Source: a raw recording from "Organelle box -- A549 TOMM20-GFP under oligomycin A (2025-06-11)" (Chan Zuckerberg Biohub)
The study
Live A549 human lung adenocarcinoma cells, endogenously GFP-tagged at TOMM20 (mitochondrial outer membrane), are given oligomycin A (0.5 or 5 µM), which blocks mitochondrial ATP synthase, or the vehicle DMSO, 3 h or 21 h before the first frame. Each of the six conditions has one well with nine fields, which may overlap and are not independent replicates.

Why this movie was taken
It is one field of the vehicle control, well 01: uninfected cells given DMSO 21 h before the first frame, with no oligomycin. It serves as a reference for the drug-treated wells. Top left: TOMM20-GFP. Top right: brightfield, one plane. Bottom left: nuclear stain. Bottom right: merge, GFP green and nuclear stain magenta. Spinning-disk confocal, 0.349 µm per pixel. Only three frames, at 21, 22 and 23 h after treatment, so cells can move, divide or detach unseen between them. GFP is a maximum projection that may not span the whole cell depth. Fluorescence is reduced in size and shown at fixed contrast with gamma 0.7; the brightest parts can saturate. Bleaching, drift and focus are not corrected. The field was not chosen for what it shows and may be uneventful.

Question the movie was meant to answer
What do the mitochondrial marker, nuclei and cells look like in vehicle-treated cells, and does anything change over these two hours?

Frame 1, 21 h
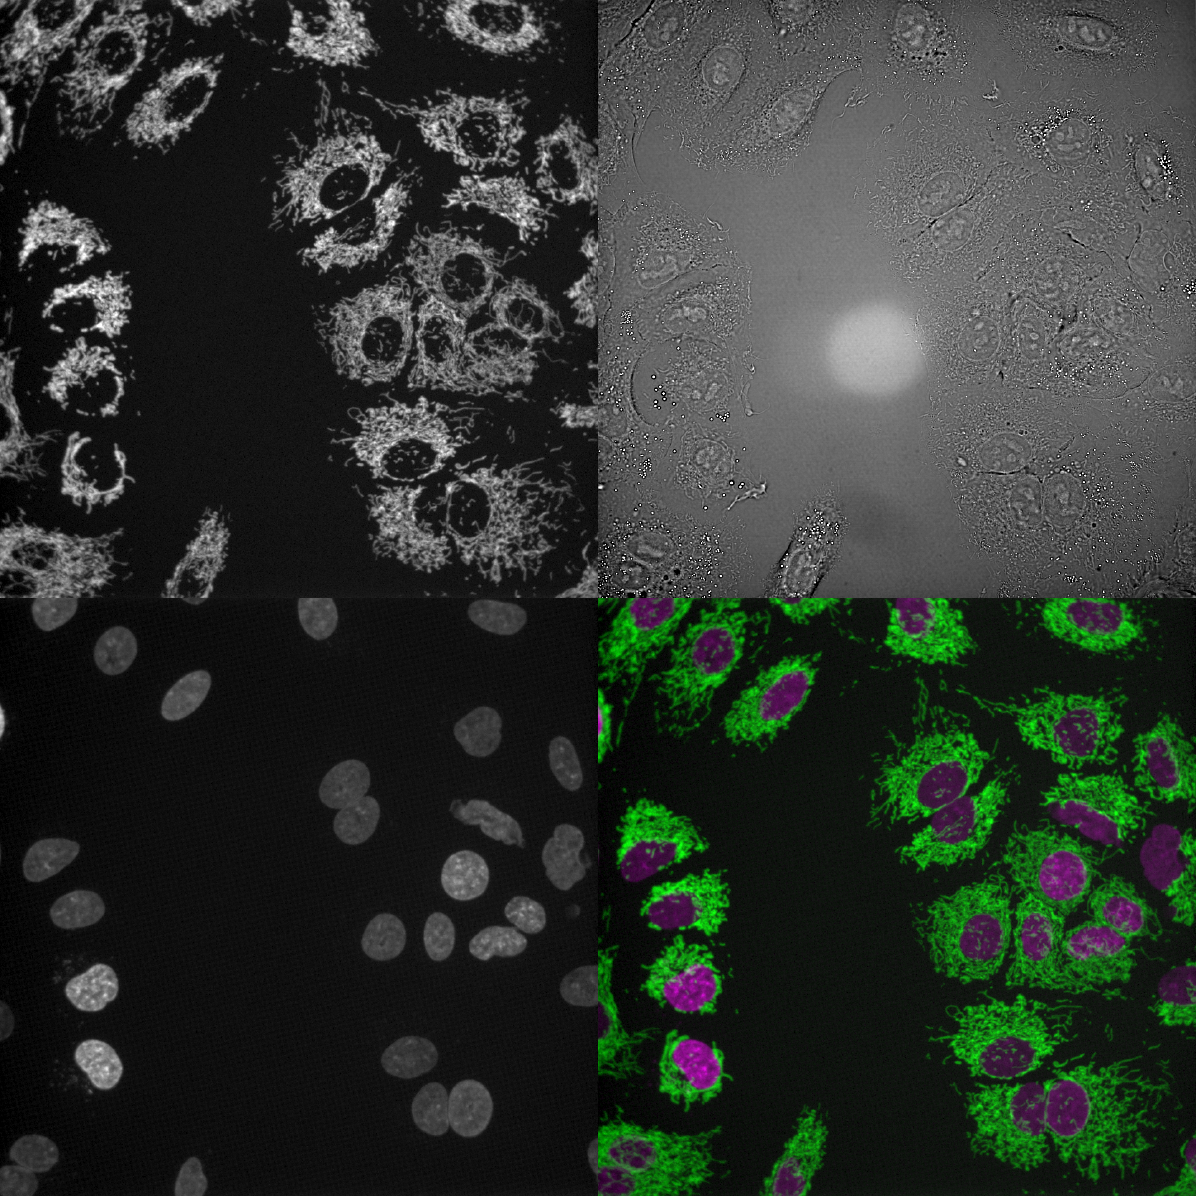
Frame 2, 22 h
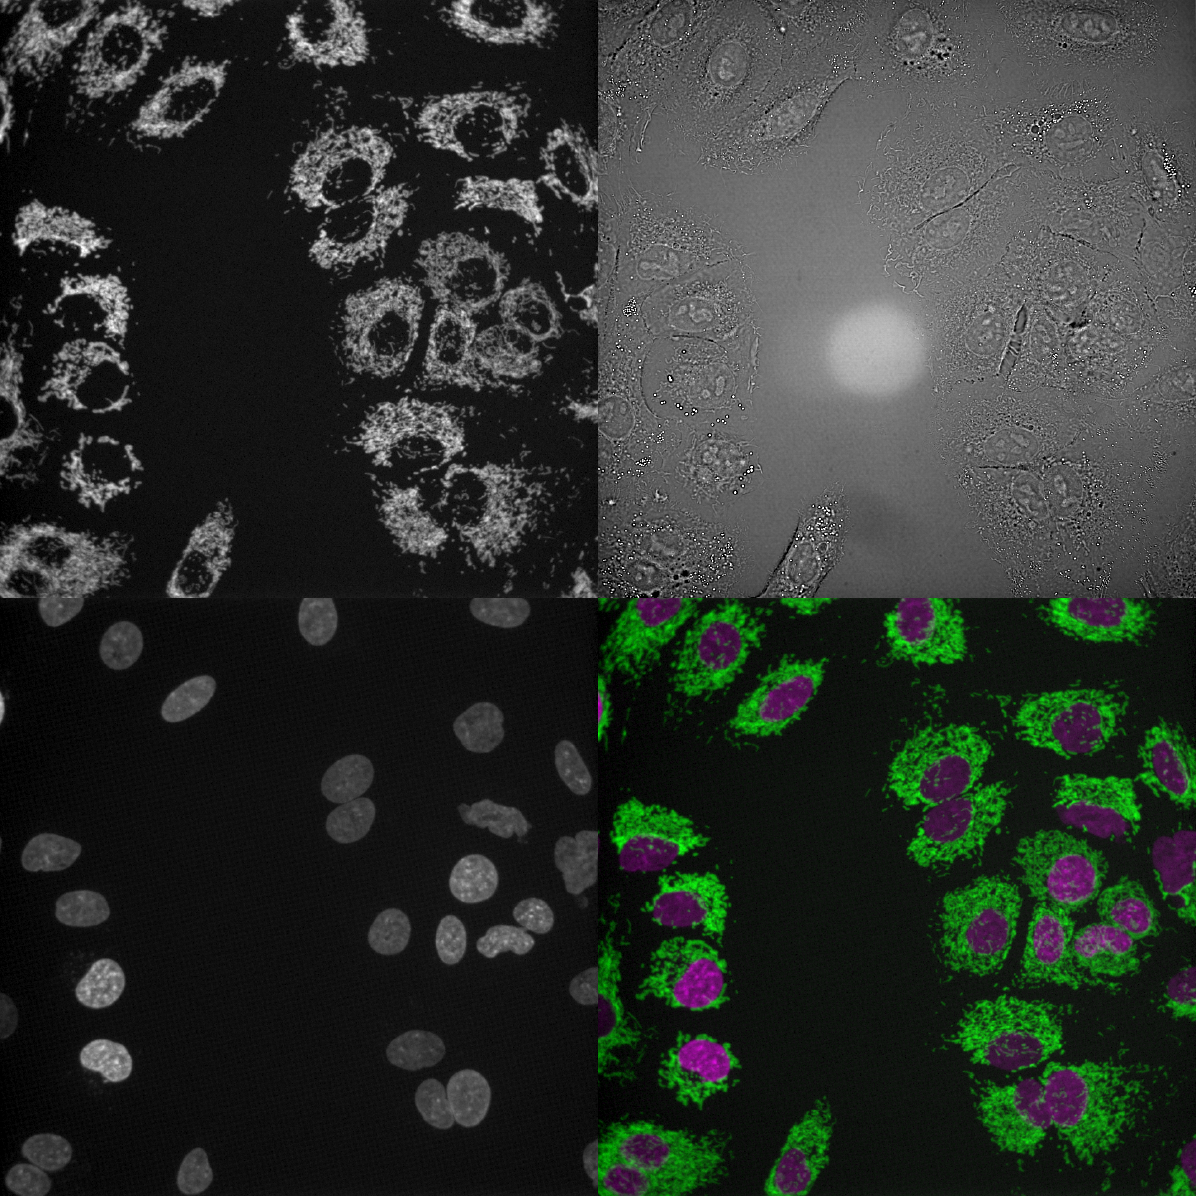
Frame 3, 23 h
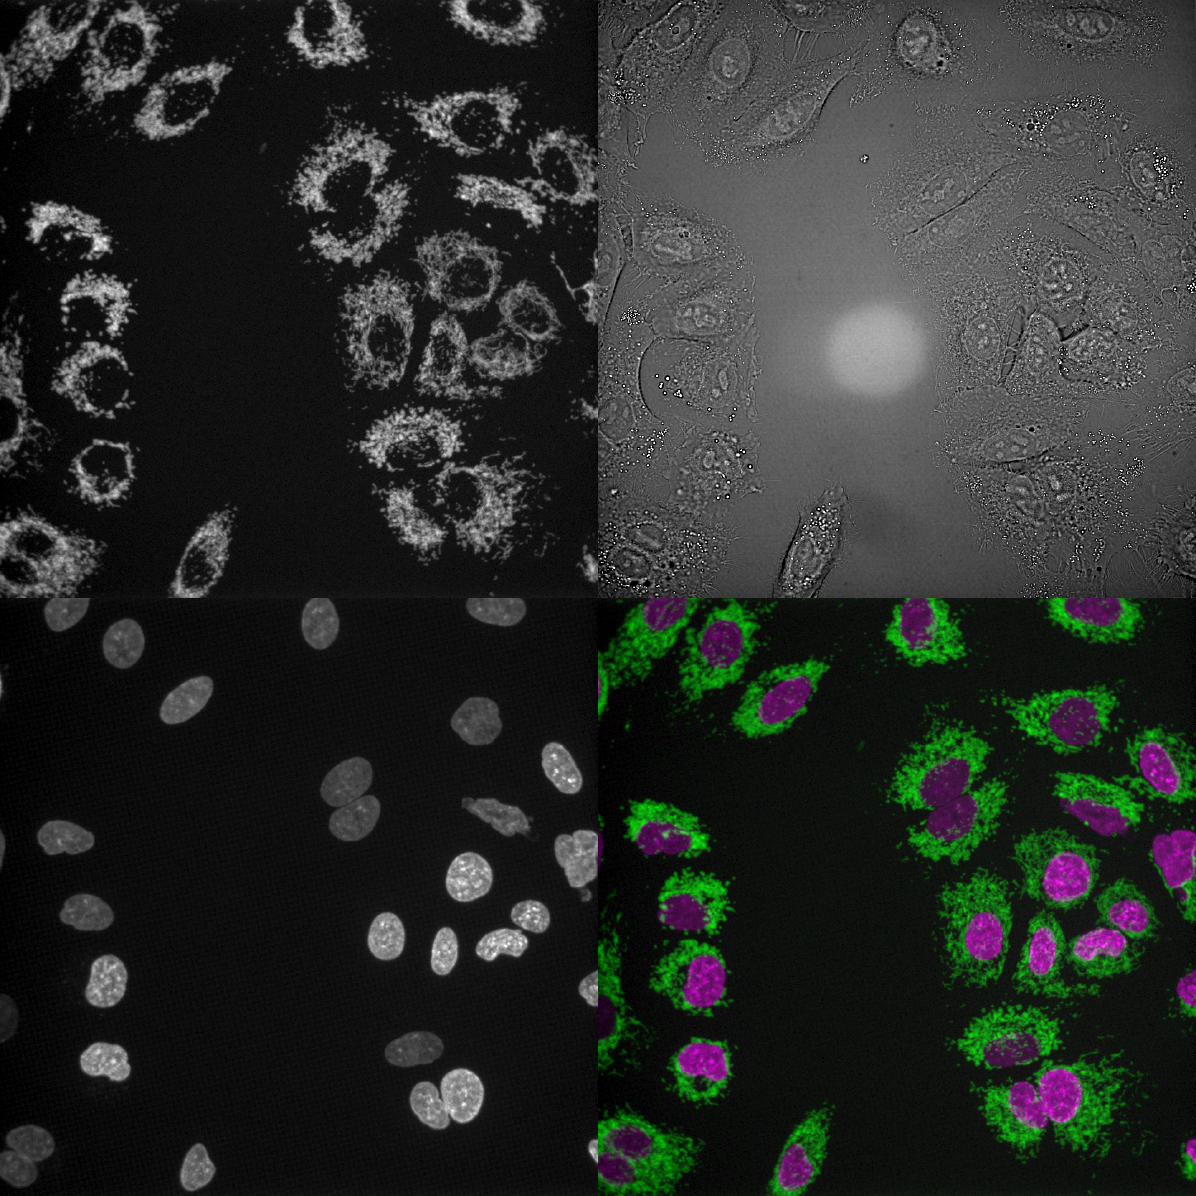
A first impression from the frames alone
A neighbourhood-patterned subset of nuclei takes on much more DNA stain within one hour, while adjacent nuclei stay dim. Between 22 and 23 h nearly half the nuclei brighten strongly and show sharper chromatin foci, although they barely changed from 21 to 22 h. The brightening cells are grouped, yet the boundary is sharp: the oval nucleus just above the brightened lower pair stays dim. An illumination change would affect all nuclei, and the notes report that total stain per nucleus rises, so compaction alone does not explain it. A switch in dye entry, efflux or chromatin accessibility in some cells is inferred. Local grouping could reflect clonal relatedness, for example in ABCG2-type efflux, or a shared local stress. No treatment was given that should cause this.

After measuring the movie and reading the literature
Some nuclei suddenly gain much more DNA stain
In six fields of lung cancer cells, 40 of 137 measured nuclei became at least one and a half times brighter with a DNA stain within one hour while most changed little; these cells often also looked altered, but the cause was not tested.

What cannot be tested comes first. There is no unilluminated control, no membrane-integrity dye, no efflux inhibitor, and the dye is not named. The cause is therefore inferred.

What is seen is a sharp rise in nuclear DNA stain in some cells. In the vehicle field 8 of 20 measurable nuclei rose 1.64- to 3.00-fold between 22 and 23 h, and 0 of 20 exceeded 1.5-fold the hour before. The lower touching pair rose 2.4-fold while the oval nucleus above it rose 1.13. Across six fields from three wells, 40 of 137 jumped in the last interval and 10 in the first; only 3 fell between 1.3 and 1.6. Vehicle fields account for 31 of 108, so oligomycin is not needed.

Could the data processing produce it? The panels are reduced and gamma-coded, and the stain's projection is not documented. An integral over a projection is not strictly total dye. In well 04 jumping nuclei shrank, and edges sharpen slightly. Yet 25 nuclei of stable area jumped, median 2.28-fold, and 12 shrinking nuclei did not. Saturation affects only well 02 above the 2% level; leaving those nuclei out does not change the plateau.

The plateau is the best clue. None of 19 bright nuclei jumped, while nuclei of intermediate brightness jumped more than expected (13 v 7.0). This resembles dye filling after exclusion fails. Brightfield contrast over the nucleus rose in 32 of 40 jumping nuclei and 33 of 97 others. By eye, well 04 cells retract and well 02 cells bleb, which suggests stress.

Several measurements do not fit. Eight jumping nuclei lack the contrast change. GFP loss and GFP extent do not separate the groups, early risers spread slightly, and non-jumping cells drew in more in the main field. So the general mitochondrial fragmentation does not select the cells that jump. Brightfield brightness also fell by about a tenth in all fields at frame 3, so a handling event cannot be told from cumulative exposure.

The neighbourhood pattern is not established: it is borderline in the main field, and the pooled result disappears without the well 04 field.

The nearest work opened, PMC5113006, shows dynamic ABCG2-driven Hoechst exclusion in A549 populations. What remains new is seeing individual attached cells change state at hourly frames. The practical point is that nuclear stain brightness is not a stable label in the six fields examined.

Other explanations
Efflux change without injury (about 12%): for, A549 exclusion of Hoechst is dynamic and most cells in main stay attached; against, accompanying brightfield change in 32/40.
Handling or environment event before frame 3, such as dye top-up, temperature or medium (about 13%; could also be the stressor above): for, mean brightfield falls about 10-12% at frame 3 in all six fields, and 40 of 50 jumps are in that interval; against, 10 came earlier, 0/19 bright nuclei jumped, and field 2002 falls in median (0.86). Elapsed time, exposure number and this event cannot be separated.
Shape, concentration or projection change (about 8%): for, shrinkage in well 04, slightly sharper edges, unknown projection of the stain; against, stable-area jumps of median 2.28-fold and shrinking nuclei that do not jump.
Chromatin accessibility (about 5%): for, sharper foci; no test here.
Uneven illumination or dye gradient (about 2%): adjacent dim and bright nuclei.
Oligomycin as a necessary cause: excluded, vehicle fields show 31/108 jumps. Whether it changes the rate is untested.

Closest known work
Nearest: PMC5113006 (opened): A549 populations vary dynamically in ABCG2-driven Hoechst exclusion, and single-cell clones regenerate both states. Same cell line and dye kinetics; differs in flow snapshots, no switch watched in single cells. 
PMC6123973 (opened): live Hoechst signal fluctuates through efflux; after saturation only marginal changes, in H322 cells. 
PMC11468280 (opened): Hoechst inhibits proliferation above low doses; phototoxicity not excluded at high magnification. No dye jump in passages read. 
PMC3599614 (opened): no Hoechst toxicity seen over 6 h in neurons, which speaks against dye toxicity alone. 
PMC4611486 (opened; abstract): light damage grows at shorter wavelengths; no dye uptake in passage returned. 
PMC11853634, PMC10620154: abstracts only. 
Left as new: seeing the near two-state rise in attached cells at hourly frames; the mechanism is not new or tested.

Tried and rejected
Earlier statement that frame 2 state predicts nothing: corrected. Rank tests on stain, area, texture, shape, GFP and brightfield contrast gave p 0.34-0.92, but binning by brightness shows intermediate nuclei jump more and bright ones never. The all-or-none claim was kept only as near two-state (3/137 between 1.3 and 1.6). Compaction rejected as the sole cause, not as a contributor in well 04. Retraction by GFP extent: not supported overall. Neighbour clustering: not robust. Image correlation suggested overlap of some well 01 fields (0.85, 0.94), but nucleus matching did not. Threshold 1.3 raises first-interval counts (main 3/20, well 02 7/29, well 04 7/30), so the contrast between intervals is weaker at that cut. A check stopped on an error and was rerun as; a check stopped after its main tests.

